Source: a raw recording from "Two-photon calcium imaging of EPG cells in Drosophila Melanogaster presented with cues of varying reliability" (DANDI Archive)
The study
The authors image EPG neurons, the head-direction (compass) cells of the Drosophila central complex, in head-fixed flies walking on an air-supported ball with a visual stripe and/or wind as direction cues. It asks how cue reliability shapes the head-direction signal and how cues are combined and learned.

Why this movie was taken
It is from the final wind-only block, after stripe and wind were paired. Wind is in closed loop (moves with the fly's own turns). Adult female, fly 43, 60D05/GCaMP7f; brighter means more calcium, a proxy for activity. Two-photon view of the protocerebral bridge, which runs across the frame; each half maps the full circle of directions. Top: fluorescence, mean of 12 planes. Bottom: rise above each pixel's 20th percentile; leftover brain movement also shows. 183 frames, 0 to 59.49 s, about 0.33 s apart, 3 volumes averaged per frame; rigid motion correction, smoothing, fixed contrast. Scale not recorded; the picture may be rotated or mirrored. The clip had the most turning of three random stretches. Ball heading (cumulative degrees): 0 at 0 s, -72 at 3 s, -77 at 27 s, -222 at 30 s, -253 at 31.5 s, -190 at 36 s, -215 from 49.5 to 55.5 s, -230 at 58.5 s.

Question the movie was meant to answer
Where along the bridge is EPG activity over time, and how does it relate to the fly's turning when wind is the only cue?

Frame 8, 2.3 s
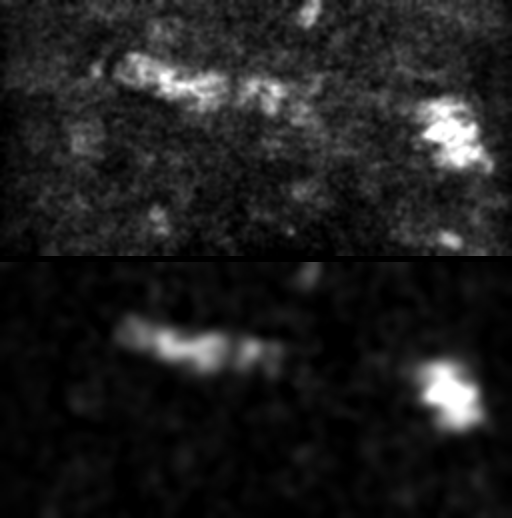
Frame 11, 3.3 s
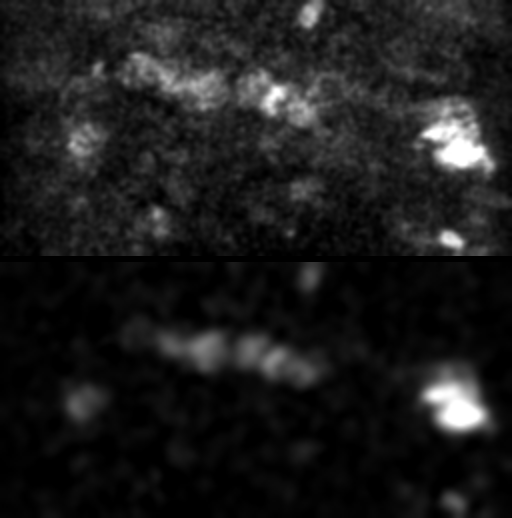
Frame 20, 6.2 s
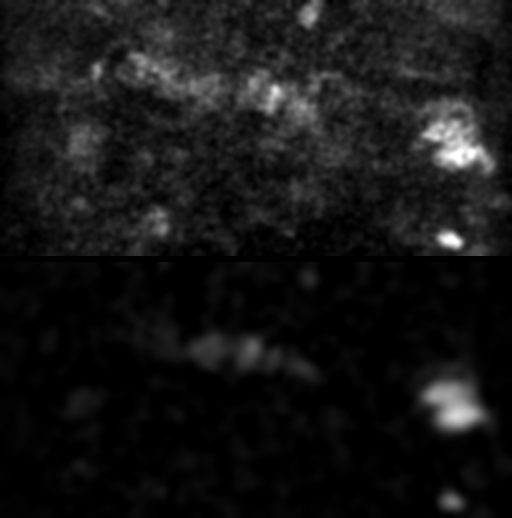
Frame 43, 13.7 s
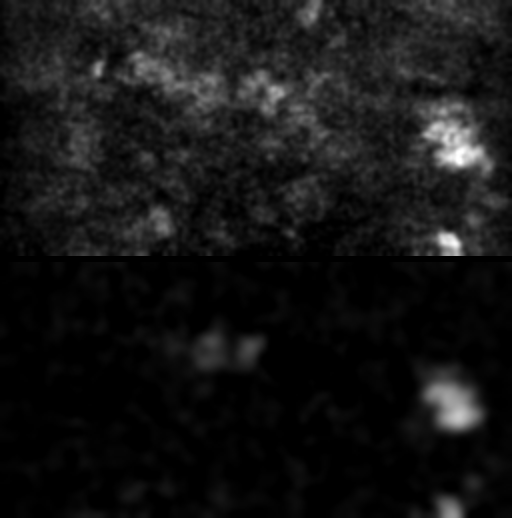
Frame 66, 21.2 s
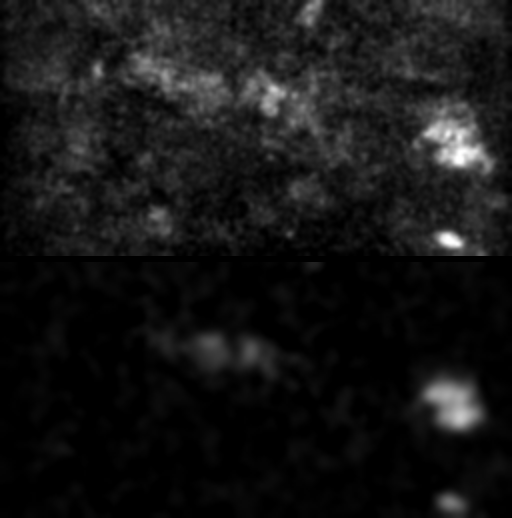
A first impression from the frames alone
A spot used as a focus control seems to follow the heading-tuned activity of the nearby end glomeruli, so it may be an EPG cell body or neurite. Frames: the spot is dimmer at 2.3 s and brightens by 3.3 s as the bump moves into the end glomeruli. It stays bright while that end is active to about 29 s, is weak from about 30.4 to 36 s when that end is silent, and brightens again around 37.3 and 40.5 s and clearly at 43.5 s, when the end glomerulus relights. It is still bright at 44.1 s after the glomerulus has collapsed, and is dimmer again by 51-52.6 s and at 58.5-59.5 s. Established: 60D05 labels EPG neurons including their somata, and somatic calcium can be slower than axonal calcium. Inference: the spot may be a cell body or neurite of an EPG neuron tuned to that heading. If so, the notes used a compass element as a movement control, which weakens their focus arguments. Its brightness does not follow glomerular amplitude strictly, and it sits at the frame edge, so focus changes remain a real rival.

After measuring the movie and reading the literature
Spots beside the fly compass follow it slowly
In one fly, a small bright spot beside the compass brightens when one end of the compass is active and fades about a second later, as the body of a compass cell might, so it is not a neutral marker of focus or movement.

A compass neuron's cell body lies outside the protocerebral bridge (established), so a labelled body in view should glow at that cell's heading. The decisive checks, separate planes, a traced neurite or an inert colour, cannot be made here. What can be measured is timing.

Seen: the spot below the right end of the bridge is dim at 1.6-2.3 s, bright from about 3 to 29 s while the end glomerulus is active, weak after the bump leaves, and revives at 43.5 s. It trails: at 44.1 s the glomerulus is back to 106 from 219 while the spot is at 176 of 183. A one-second leaky average of the end glomerulus matches it (r 0.95, null maximum 0.89). A fit to the first half predicts the second (r 0.81), against a null maximum of 0.51.

Could the processing have made this? The clip was chosen for turning, so few headings are sampled. Averaging 12 planes may merge depths, and three-volume averaging affects spot and bridge alike, so it does not create a lag. Clipping is excluded by the unclipped bottom panel (r 0.96). Edge padding is real and those frames were dropped. Confounds alone explain 77% of variance, but partial r remains 0.85.

Counts: 5 of 19 off-bridge spots pass their null clearly, all in fly 43; 4 pass narrowly; 10 do not. All 5 lag, whereas bridge sites mostly need no lag. So the lagged tuning is shown for one fly, not for EPG cells in general.

Against: the top-edge spot seems to oppose this one, but only through the large turn (r -0.04 after 34 s). Spots U and L do not keep their bridge profile between the fly's two movies (0.22, 0.26). The present spot resembles S2 by tuning but S3 by position, so the same cell was not followed. Two fly 33 passes share a common signal (r 0.78) and fail in its other movie.

Inferred, untested: that it is an EPG soma, and that calcium rather than indicator is slow. A neurite or another 60D05 cell remains possible. Different lags between cells are not established.

Use: this spot is not a safe neutral focus control. I no longer claim the same with equal force for the top spot, although it passes its null (0.88 vs 0.76).

The source paper masks the bridge before analysis, and my searches found nothing on cell bodies. The nearest opened paper reports prolonged calcium in Kenyon cell somata (PMC5960692). What is left as new is a candidate compass-cell example, useful mainly as a caution.

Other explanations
1. Focus or brain movement as main cause (about 5%). For: frame edge, real smearing, confounds alone explain 77% of variance (R2 0.77; glomerulus alone 0.90), one-off S-U opposition could arise if focus changed differently at two depths. Against: partial r 0.85; the lagged 43.5 s transient; sibling spots differ; 12 planes at 5 um steps are averaged.
2. Optical spill from the end glomerulus (about 3%). Against: spill would not lag; ring around S has mean 38, SD 3.8, against spot SD 43.
3. Coincidence of slow steps (about 3%). For: full-clip null reaches 0.89. Against: the second half alone, r 0.81 against null maximum 0.51.
4. A neurite, or another 60D05-labelled cell (about 20%). Not excluded.
5. Slow indicator readout or buffering rather than slow calcium: not separable here.
6. A shared brain-wide or movement signal in fly 33: its spots a and b correlate with each other (0.78 in the wind movie, 0.25 in the other), so those two passes may not be heading tuning.

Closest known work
Nearest opened: PMC5960692 (passages): prolonged odour responses are significantly more frequent in Kenyon cell somata than in their dendrites. Same: fly somatic calcium outlasting that of processes. Differs: olfactory cells, odour stimulus. Left as new: a candidate case beside the compass, in one fly.
PMC5440168 (opened, passages): P-EN somata (under 5 um) recorded electrically, in broad agreement with calcium imaging of processes. Differs: P-EN, no soma calcium.
PMC10705278 (opened, passages): PFNa recorded from somata, tuned to heading. Differs: cell type and method.
PMC10881393 (opened, passages): PFL3 recordings; nothing found on EPG soma calcium.
PMC12321575 (source, opened in part): bridge ROIs only.
Recordings from EPG somata exist to my memory; my search did not find one, so this is only a lead.

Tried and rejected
- Box sum of the spot: inflated by edge padding. Identical-row count missed padding; gradient ratio used.
- Neighbouring end sites as predictors: one gives test r from 0.06 to -0.31, the other r 0.51-0.68 with strongly negative R2.
- Not above the null maximum, all 10: main L (0.62 vs 0.73); stripe-movie L (0.96 vs 0.96) and U (0.85 vs 0.87); fly 33 wind c (0.49 vs 0.50) and d (0.10 vs 0.63); fly 33 stripe+wind a (0.52 vs 0.60), b (0.64 vs 0.68) and c (0.45 vs 0.53); fly 36 a (0.23 vs 0.36) and b (0.79 vs 0.92).
- Narrow passes, all 4: fly 33 wind a (0.67 vs 0.66) and b (0.64 vs 0.59), neither of which passes in that fly's other movie; fly 33 stripe+wind d (0.97 vs 0.95); fly 40 b (0.75 vs 0.68).
- The fly 40 spot on the bridge passes (0.70 vs 0.60, no lag) but is 59% clipped and sits in the bridge; not counted.
- Background patches correlate with the lagged glomerulus at -0.17 to -0.68, so background is not inert, though opposite in sign to S.

